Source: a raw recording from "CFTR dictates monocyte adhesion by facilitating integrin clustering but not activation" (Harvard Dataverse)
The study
The authors examine how CFTR, the channel mutated in cystic fibrosis, bears on integrin-dependent monocyte adhesion. The flow-chamber recordings cover three experiment days, with or without the chemokine CCL2 and with 0, 10 or 50 µM CFTR inhibitor.

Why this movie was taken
It is one of many fields collected to compare these treatments. This field has no inhibitor and no CCL2 (the latter inferred from folder label NA, 'Vehicle' in the sheets). The run is labelled '5P10I'; the paper describes a chamber coated with P-selectin and ICAM-1. The monocytes' source is not recorded for this assay. Single panel, transmitted light with DIC-like relief, no fluorescence; integrins are not labelled, so their clustering and activation cannot be seen. Dark bands at top or bottom appear to be channel walls. Flow runs right to left (inferred from motion). 512 x 512 px, about 0.97 µm per pixel (inferred); 30 raw frames, 0.1 s apart (inferred), 0 to 2.9 s, without registration or shading correction. Shear stress and time since perfusion began are unknown; cell density differs between fields. 'Adherence' names the assay, not each cell's behaviour.

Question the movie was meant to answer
How do monocytes in this field behave under flow without CCL2 or CFTR inhibitor, and which, if any, stay in place?

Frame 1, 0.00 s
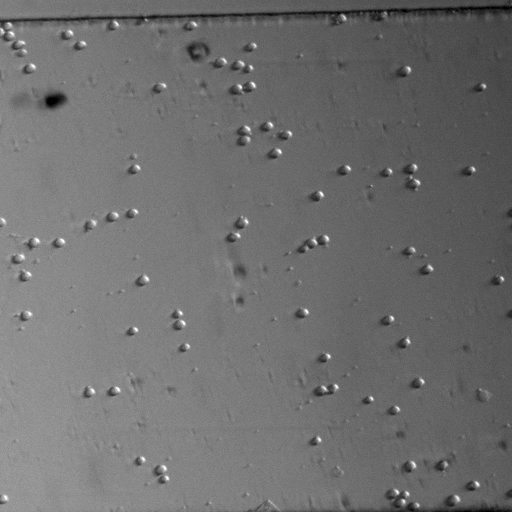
Monocytes here are meeting a minimal stand-in for an inflamed vessel wall, a chamber floor reportedly coated with P-selectin and ICAM-1. In other leukocyte work, P-selectin is caught by PSGL-1 on microvilli through fast, short-lived bonds, so cells tether and roll. Firm arrest usually needs β2 integrins such as LFA-1 and Mac-1 to shift from a bent, low-affinity state to an extended one that grips ICAM-1. Chemokines such as CCL2, acting through CCR2, drive that shift within a second or less. With neither CCL2 nor CFTR inhibitor, this field probes baseline behaviour: whether selectin capture, plus any integrin activity the cells already have, can hold them against flow.

Several dozen monocytes lie in sharp focus near the floor, scattered singly or in pairs and short chains. They are compact and round, roughly 10–12 µm across, with no obvious spreading or leading edge, so they have not visibly progressed to crawling. Some clusters could reflect captured cells slowing or snagging later arrivals, but chance settling or clumps already in suspension would look the same. Rolling, arrested and merely settled cells are all round at this stage, so one frame cannot separate them; displacement over the next 3 seconds should.

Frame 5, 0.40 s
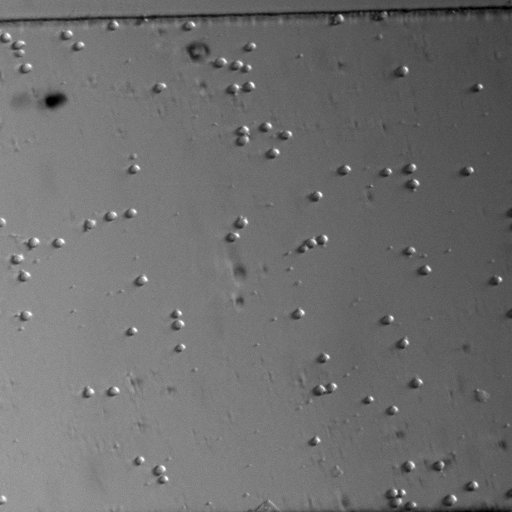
Most monocytes are creeping downstream rather than holding fast, and they do so at very different speeds, as expected if transient bonds restrain them. Many advance only about 1 µm in 0.4 s, while the fastest cover roughly 4 µm (about 10 µm/s), less than half a cell diameter. Others, such as the cell just below a small fixed particle, show no clear displacement. Fixed floor debris stays put, so the cells themselves are moving.

This slow travel fits rolling, in which PSGL-1–P-selectin bonds probably form at the front and break at the rear. Pauses would come from chance bond numbers or a few active integrins. One cell below a vertical pair barely moves at first, then advances mostly in the second half, suggesting a tether giving way. In the first 0.2 s two unattached cells cross as motion-blurred streaks at about 1.7–2.2 mm/s, hundreds of times faster than a typical creeping cell. They may travel higher above the floor, but the gap makes simple near-wall drift an unlikely explanation.

Some adjacent cells near the upper wall separate, weakening the suspended-clump explanation for them. Such brief stillness does not yet establish arrest.

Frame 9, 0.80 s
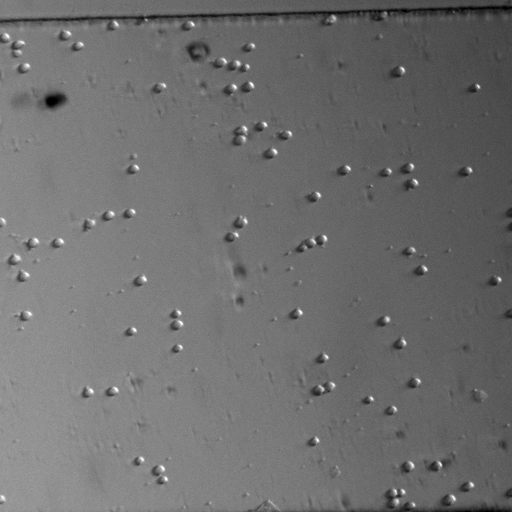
The monocyte population keeps slipping downstream at very uneven speeds, as expected when each cell hangs on its own changing set of short-lived bonds. One cell beside the upper wall covers about 7 µm (roughly 19 µm/s) and speeds up on the way, from about 10 to 25 µm/s, so its bonds are probably failing faster than new ones form. Many others creep only 1–2 µm. Several show no measurable shift, including the leading cell of the trio near the ring-shaped debris. Its two followers advance about 2 µm toward it, so these three are held independently.

Variation within a small group argues against uniform drift: one cell moves about 4 µm, mostly mid-interval, while its neighbour, barely a diameter away, hardly moves. A tether probably failed before new bonds slowed it. On another cell, a small surface knob shifts toward the downstream side, suggesting the cell is turning as it rolls, although membrane ruffling could look similar.

The cell below the fixed particle may now have crept about 1 µm, so brief stillness can be just a pause. Arrest remains unproven.

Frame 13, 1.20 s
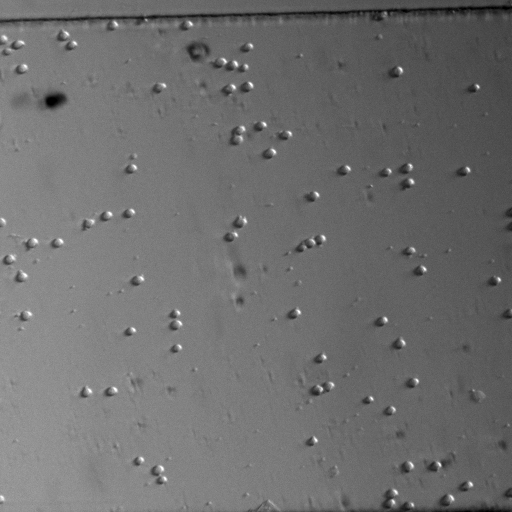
Some monocytes lose their hold altogether while most keep slipping. The accelerating cell beside the upper wall tears free just after 0.8 s and is swept along the wall as a lengthening blur, at about 0.6 mm/s at first and then about 1.3 mm/s, nearly reaching the downstream edge by 1.2 s. A small cell in the cluster near the lower wall breaks off between 0.9 and 1.0 s and streams away at about 1.7 mm/s, while its neighbours remain. Freed cells thus travel hundreds of times faster than those creeping 1–3 µm in 0.4 s, so the creeping cells must be restrained, probably by selectin bonds.

Losing hold need not end in loss. A small cell near the downstream edge, tucked beside a larger one that barely moves, hops about 8 µm by 1.0 s, blurred between two positions at 0.9 s, then gains only about 2 µm more. New bonds, a surviving tether or contact with its neighbour probably stopped it.

The cell below the fixed particle gains about 2 µm, so its earlier stillness was a pause. The leader by the ring-shaped debris has held since 0 s, about 1.2 s, a stronger arrest candidate. Without added CCL2, basal integrin–ICAM-1 binding could explain this, as could integrins switched on near ligated PSGL-1, which takes under a second in neutrophils on P-selectin (PMC9692129), many selectin bonds or nonspecific sticking.

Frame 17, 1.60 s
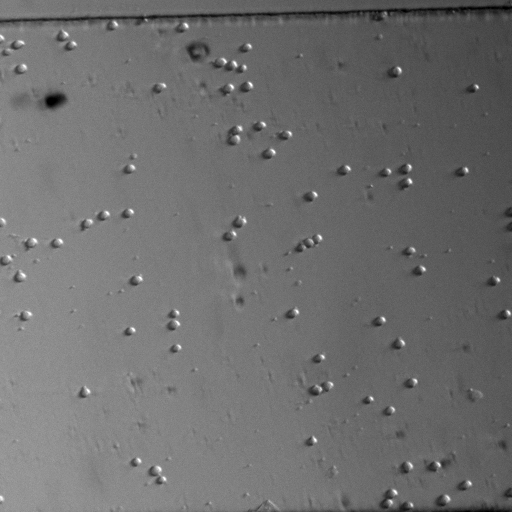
The monocytes' hold is still reversible: one is torn away while its neighbours keep rolling or hold. The upstream member of a well-spaced pair near the lower left speeds up from about 2 to 10 µm/s, covering nearly 3 µm over 0.3 s, then leaves within the next tenth of a second, while its partner continues slowly. A faint streak runs from its last place to the downstream edge, so it entered the stream at roughly 1 mm/s or more rather than lifting out of focus. Its acceleration beforehand suggests that its tethers failed one after another until too few remained.

Among the retained cells, the fastest cover about 4 µm (10 µm/s). One of these lies beside the upper wall, where the previously freed cell had just swept past; a bump or its wake may have loosened it, though chance is as likely. In the chain of three at mid-field, the rear cell advances about 3 µm and the leader only 1 µm, so the chain tightens, suggesting each cell is restrained separately.

The leader beside the ring-shaped debris has now held about 1.6 s, strengthening its case for arrest. Several other cells also show no measurable shift this interval, but the departure shows that slow movement does not guarantee secure adhesion.

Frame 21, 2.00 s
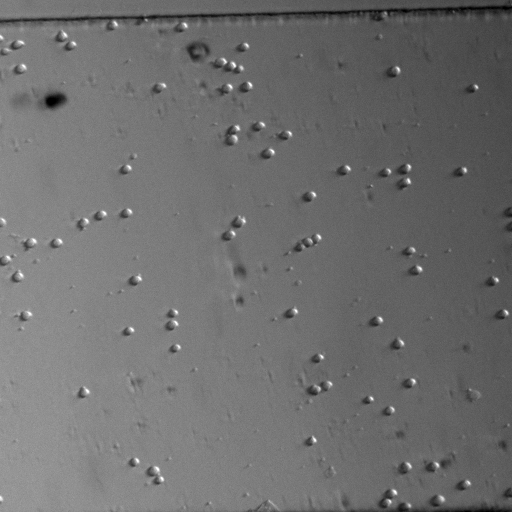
Monocytes keep gripping and slipping, and one now shows how quickly the hold can shift. The cell below the small fixed particle, nearly stationary at first, jumps about 2.5 µm in the first tenth of a second (roughly 25 µm/s), then adds only about 1 µm over the next 0.3 s. A load-bearing tether probably broke and the cell caught again on new or remaining bonds; neutrophils rolling on P-selectin make such forward microjumps when a single tether breaks (PMC4928115). This brief lurch is harder to explain by steady near-wall drift.

Elsewhere, a cell by the lower wall covers about 6 µm, and several advance 3–4 µm. One right-hand cell moves about 3 µm while the neighbour just above it shows no clear shift. No obvious detachment occurs here.

The leader beside the ring-shaped debris has held for about 2 s as its rearmost follower closes by about 3 µm. It is still an arrest candidate, possibly through basal integrin–ICAM-1 binding, but the jumping cell shows that a long pause can still end in a slip.

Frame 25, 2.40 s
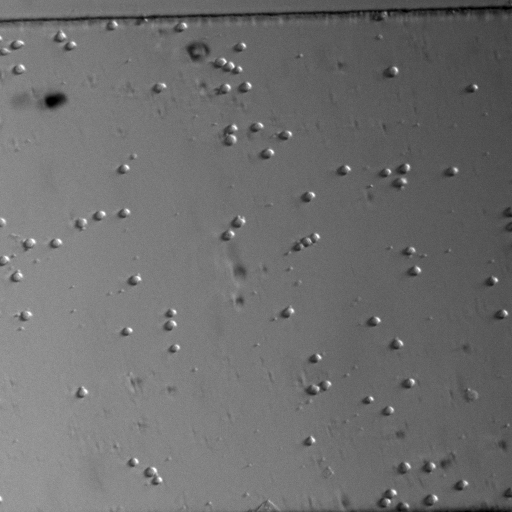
The monocytes continue to alternate between holding and slipping, and none is clearly torn loose over this interval. A cell on the upstream side lags at first, then makes most of its roughly 9 µm advance in the last 0.2 s, blurring as it lurches. A cell below mid-field holds nearly still, slips about 2.5 µm within a tenth of a second, then slows again. Both slips begin between 2.2 and 2.3 s, but the typical cell keeps to about 0.2–0.3 µm per tenth of a second throughout, so a shared surge in flow is unlikely; local tether failure followed by recapture fits better, with the timing probably chance.

In the close trio upstream of mid-field, two cells barely shift, while the lower one moves about 4 µm, mostly late, and its outline changes as a bump appears on its underside. It is probably turning as it rolls, though membrane ruffling is also possible.

The leader beside the ring-shaped debris has now held about 2.4 s while its followers advance 1–2 µm. It remains the best arrest candidate, but its round shape does not reveal whether integrins, selectin bonds or nonspecific sticking hold it.

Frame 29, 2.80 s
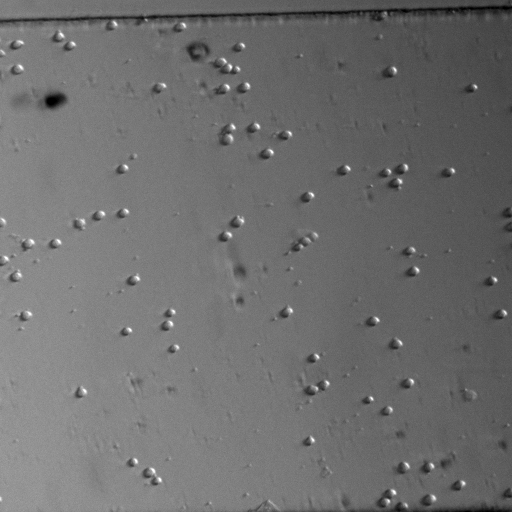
Most monocytes are still rolling on reversible bonds, and one may be losing its grip as this frame is recorded. The rear cell of the mid-field chain of three stays sharp through 2.7 s, then suddenly looks pale, with a haze on its downstream side. It is probably breaking loose during the exposure. An unattached cell sweeping overhead is less likely, since the one that crosses near the upper wall between 2.4 and 2.7 s leaves a streak some 200 µm long in each tenth of a second, not a local haze.

Elsewhere, the lower cell of a vertical pair advances about 3 µm while its partner gains only about 1 µm, so each is restrained separately. In the close trio upstream of mid-field, the lower cell gains about 4 µm, and its underside bump, carried along but only about half as far, now sits toward the upstream side. That fits a surface feature on a rolling cell; a particle left on the floor would not have advanced.

The leader beside the ring-shaped debris has held for about 2.8 s while its middle follower closes up. Several isolated cells also show no clear shift. Without added CCL2, a minority thus stay put briefly, possibly through basal integrin activity, but lasting arrest is unproven.

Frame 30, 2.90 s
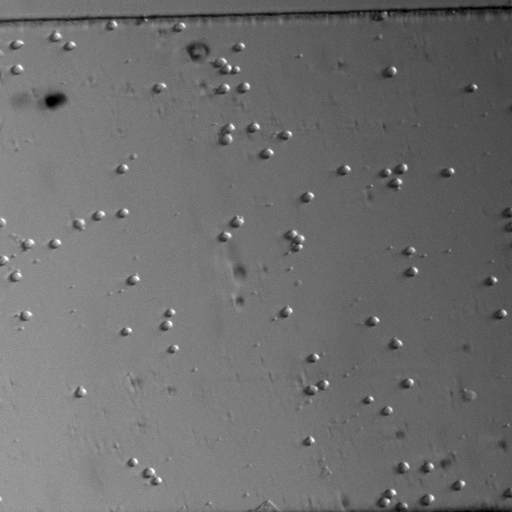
One monocyte in the mid-field chain probably lost its tethers and was recaptured almost at once. The rear cell is gone from its place, but three sharp cells remain, one now downstream of the others. The earlier haze lay along the path between, so the pale cell was most likely caught mid-hop. It would have travelled about 20 µm in roughly 0.1 s, passing its neighbours, while the middle cell slips 6–7 µm and the leader holds. Freed cells earlier covered 60–170 µm in that time, so this one was probably loose only for an instant or stayed partly held. Contact between neighbours may have braked the hop or started it. Identities cannot be followed through the jump: rear and middle cells may each have moved about 14 µm, or an arriving cell may have replaced a lost one.

Elsewhere one cell near the upper wall advances about 3 µm, but most barely shift. The leader beside the ring-shaped debris has held for the full 2.9 s. Without added CCL2, then, most cells roll or slip and a minority stay put for the recording, too briefly to establish stable, integrin-dependent arrest.

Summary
Monocytes on this reportedly P-selectin/ICAM-1-coated floor behave like cells held by reversible bonds, probably mostly PSGL-1–P-selectin. As bonds break upstream and form downstream, flow rolls the cell forward in uneven steps. From 0 to 2.9 s, most of roughly 70 cells moved downstream, typically at about 1–7 µm/s (median about 3 µm/s), while around eight showed no measurable displacement. Neighbours often moved independently, and the typical speed stayed constant, which argues against shared drift or flow surges. The cell below the fixed particle barely moved until about 0.8 s, lurched about 2.5 µm just after 1.6 s, and ended about 11 µm downstream, so a pause was not arrest. Three cells tore free between 0.8 and 1.6 s and left as motion-blurred streaks at roughly 0.6–1.7 mm/s, hundreds of times faster than rolling cells. Two of them accelerated first, as if their bonds failed in succession. Other losses were caught: a small cell near the downstream edge hopped about 8 µm at 0.8–1.0 s and stopped, and at 2.8–2.9 s the mid-field chain rearranged, most likely because one cell was recaptured about 20 µm downstream. Cells stayed round; none visibly spread or crawled.

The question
The movie answers partly. Without CCL2 or inhibitor, most cells travel slowly and unevenly, as expected for rolling, and a few are lost (0.8–1.6 s). Comparing 0, 0.8, 1.6, 2.4 and 2.9 s, the cells that stay include the leader beside the ring-shaped debris, the isolated cell upstream of the dark floor spot, the upstream-most cell of the group of five above mid-field, and several isolated cells elsewhere. These held for the whole recording, but 2.9 s is too short to establish stable arrest. Basal integrin activity, integrins switched on locally by PSGL-1 engagement (known within a second in neutrophils on P-selectin, PMC9692129), selectin bonds and nonspecific sticking look alike here. The freed cells' speed shows that the slow cells are restrained, though which molecules restrain them is inferred. A second field without CCL2 or inhibitor looked similar (median travel about 8 µm, against 10 µm here), and one with CCL2 was somewhat slower (about 6 µm) with more holders, but single fields of differing density cannot establish any effect of CCL2 or CFTR.

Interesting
1. The holders were already still at 0 s, and no cell clearly converted from rolling to lasting hold. They may be a distinct, pre-activated subset, or sit on stickier floor patches. Confidence is high for the persistence, low for the cause. Longer recordings with β2-integrin blockade, P-selectin blockade and uncoated lanes would separate these.

2. Two pale, low-relief, angular bodies in the lower part of the field crept about 11–14 µm downstream, at speeds overlapping those of the cells. They could be dead-cell ghosts or membrane fragments that still bind P-selectin, or loose debris. Motion is fairly certain, identity is not. Viability, CD14 and PSGL-1 staining, with P-selectin blockade, would test this.

3. Neighbours may influence one another: the trio by the ring-shaped debris compacted behind its holding leader, and the mid-field chain rearranged at 2.9 s. Contact might brake cells, perhaps through L-selectin–PSGL-1, or unequal speeds might simply bring them together. Confidence is low. Faster imaging, lower density and L-selectin blockade would help.

